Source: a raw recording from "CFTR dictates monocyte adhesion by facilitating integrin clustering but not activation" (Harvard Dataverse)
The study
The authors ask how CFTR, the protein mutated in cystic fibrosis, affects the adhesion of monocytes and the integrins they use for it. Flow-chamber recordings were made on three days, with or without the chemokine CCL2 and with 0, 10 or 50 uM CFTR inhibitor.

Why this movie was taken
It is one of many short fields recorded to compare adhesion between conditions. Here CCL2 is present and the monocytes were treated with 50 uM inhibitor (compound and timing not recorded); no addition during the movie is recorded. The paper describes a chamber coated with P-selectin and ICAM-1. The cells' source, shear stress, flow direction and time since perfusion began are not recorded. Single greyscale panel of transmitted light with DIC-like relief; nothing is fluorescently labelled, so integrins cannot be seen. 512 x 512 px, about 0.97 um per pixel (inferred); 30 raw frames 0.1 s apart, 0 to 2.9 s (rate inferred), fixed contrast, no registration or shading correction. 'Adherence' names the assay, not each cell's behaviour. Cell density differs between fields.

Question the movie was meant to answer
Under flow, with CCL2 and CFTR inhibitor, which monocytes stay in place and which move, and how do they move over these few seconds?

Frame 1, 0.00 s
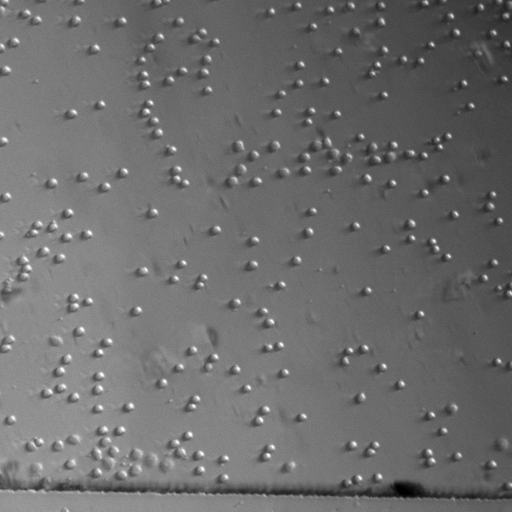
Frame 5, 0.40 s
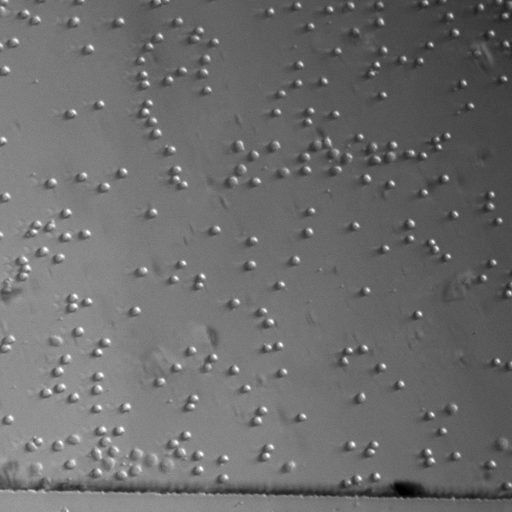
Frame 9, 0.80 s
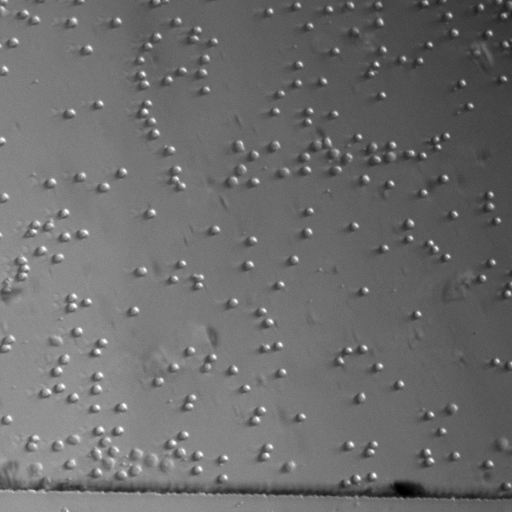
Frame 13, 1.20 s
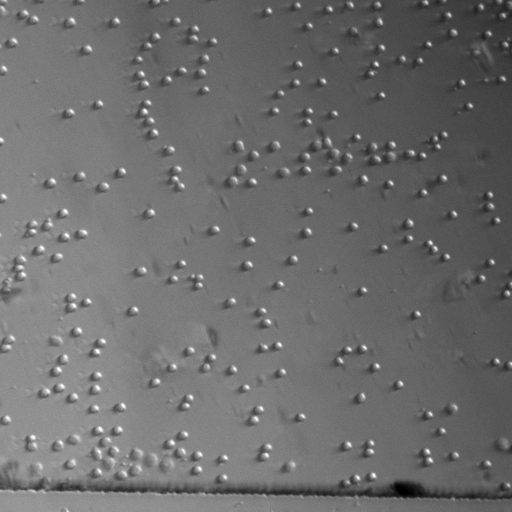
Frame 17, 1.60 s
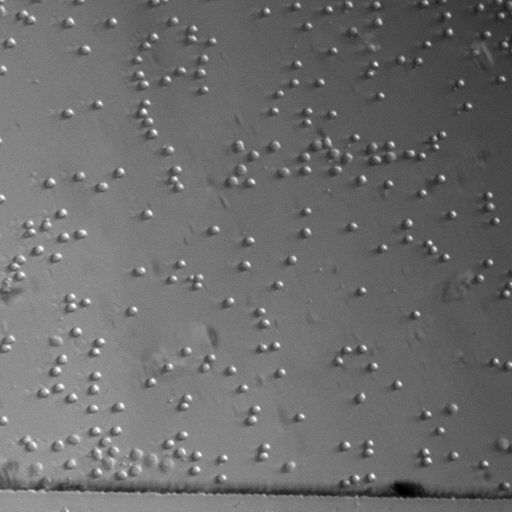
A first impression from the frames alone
CCL2 plus inhibitor leaves most monocytes in very slow, braked rolling, a possible intermediate between free rolling and arrest. Most round monocytes creep downstream at a median of about 2.3 µm/s, while free material passes at 1 to 2 mm/s. The tracked comparison in the notes gives few cells within 1.5 µm without CCL2 and about 90% with CCL2 alone. The loss of arrest here therefore has not released the cells. In other leukocytes, slow rolling can need extended, intermediate-affinity integrins as well as selectin bonds. My guess is that CCL2 still extends LFA-1 or Mac-1, but blocking CFTR prevents the clustering that would finish arrest. Dense P-selectin or low shear could give the same slow creep without integrins.

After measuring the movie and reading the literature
Slow monocyte rolling is the ordinary baseline
In one field, monocytes given CCL2 and a CFTR blocker mostly creep slowly along the surface, but monocytes given neither creep about as slowly in two other fields, so the creep gives no sign of a special half-braked state.

The question is whether monocytes that fail to arrest when CFTR is blocked are left half-braked by CCL2, or roll as unstimulated cells do. A half-braked state would suggest partly working integrins. The tests that would show this directly, integrin blockade and matched shear, cannot be run on these movies; what can be compared is how the cells move.

The first reader described the motion correctly. In this field 174 of 231 tracked cells creep downstream at a median of 2.24 um/s and 57 stay put, while faint material passes at about 1 mm/s. Still cells wander by only 0.02 um, so this is not drift. Nothing was averaged or projected.

The deciding comparison is the chamber without CCL2. There 670 of 721 cells in two fields creep, at medians of 2.20 and 1.91 um/s. The inhibitor-field rollers run at 1.09 times the pooled speed (0.96-1.21). Against one of the two fields alone they are faster, 1.17 (1.03-1.30), so exact equality is not shown, but the two no-CCL2 fields differ from each other by as much, 1.15, and the sign is opposite to extra braking. Treated rollers also pause no more often (2% against 6% and 12%) and show no excess between rolling and arrest. More tracks were lost without CCL2, yet including short tracks changes no median appreciably. The reader's notes counted cells staying within 1.5 um; a cell rolling at 2 um/s covers nearly 6 um in this movie, so 'few without CCL2' did not mean fast rolling. The reader's own refutation test is met.

Nor is 'most cells roll' general to the treatment. In a second inhibitor field 109 of 141 cells are arrested. CCL2 alone gave 94-95% arrest in both fields. Arrested cells in the main movie are clumped even away from the walls, though this did not repeat in the second field. With two fields, these movies do not establish how much the inhibitor lowers arrest.

The best explanation is ordinary slow rolling, presumably on P-selectin and perhaps with integrin help independent of CCL2; the bonds were not tested. The nearest paper opened, on HL60 cells and neutrophils, reports slow rolling on P-selectin with ICAM-1. The proposed mechanism, activation intact but clustering lost, is already the source study's conclusion in its abstract; its text could not be opened.

If flow were stronger in this field, hidden braking could survive; rough streak speeds do not suggest it. CCL2-alone rollers are too few to help (37 at 1.72, 7 at 5.17 um/s). The evidence gives no sign of a CCL2-specific intermediate, and interest is low.

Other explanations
1) CCL2-extended but unclustered integrin brakes the rollers (proposed). Predicts slower or more paused rolling than without CCL2; neither is seen. Survives only if stronger shear in this field masks braking; crude streak speeds (about 1.1 mm/s here, 1.4-1.8 mm/s without CCL2) do not suggest that, though they do not measure shear. About 3%.
2) Beta2-integrin help common to all conditions, started by P-selectin/PSGL-1 rather than CCL2. Reported for neutrophils and HL60 cells; could be part of the baseline; untested here.
3) Drift, tracking or sampling artefact. Unlikely: still cells hold to 0.02 um, moving control recovered, short tracks change nothing.
4) Local surface or time-since-perfusion effects on the arrested fraction. Plausible: in the main movie away from walls, 0.63 of an arrested cell's three nearest neighbours are arrested, 0.15 by permutation (max of 2000, 0.36). Not repeated in f6: 0.89 against 0.85, max 0.91, where nearly all cells are arrested.
5) Crowding slows cells. Not supported in main: isolated 2.12 (92), crowded 2.33 um/s (82).

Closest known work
Nearest opened: PMC10164934 (passages): HL60 cells and neutrophils on P-selectin with or without ICAM-1; ICAM-1 engagement slows rolling of ATRA-treated HL60 cells, attributed to beta2 integrin activated near PSGL-1/P-selectin within sub-seconds; LFA-1 and Mac-1 blockade was tested. Same: coating, slow rolling without chemokine. Differs: cells, known shear, no CFTR or CCL2. Left as new here: nothing beyond a baseline speed for these fields.
PMC9692129 (opened, passages): P-selectin-induced beta2 activation in flowing neutrophils, followed by slow rolling. No CFTR.
PMC13685610 (opened, passages): follow-up citing the source paper; restates that CFTR-deficient monocytes have a clustering but not an activation defect, and that clustering is needed for rolling to become firm adhesion. No slow-rolling intermediate in passages read.
PMC8417109 (not opened; abstract): intermediate beta2 conformation mediates slow rolling, high affinity arrest.
PMC11760921 (source): not available.

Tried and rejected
Slower speed, a slow shoulder or more pausing in inhibitor rollers: none against no-CCL2. Fast rollers: no accepted track above 8 um/s in six movies, but this search had no working positive control (the 20 and 40 um/s controls were skipped) and cannot exclude them; the residual images show few fast objects apart from streaks. Mover cut-off 0.3-1 um/s gives 2.17-2.29 um/s in main. First streak detector found none even where streaks were visible, so its zero is discarded; the second gives ambiguous links at unknown height. CCL2-only rollers: too few and discordant (37 at 1.72, 7 at 5.17 um/s). Data form: all raw frames of a single plane, with no projection, averaging or registration, so these could not produce the creep; the 3 s excerpt could miss slower arrest, long pauses or detachment, and fixed display contrast does not move cell positions.

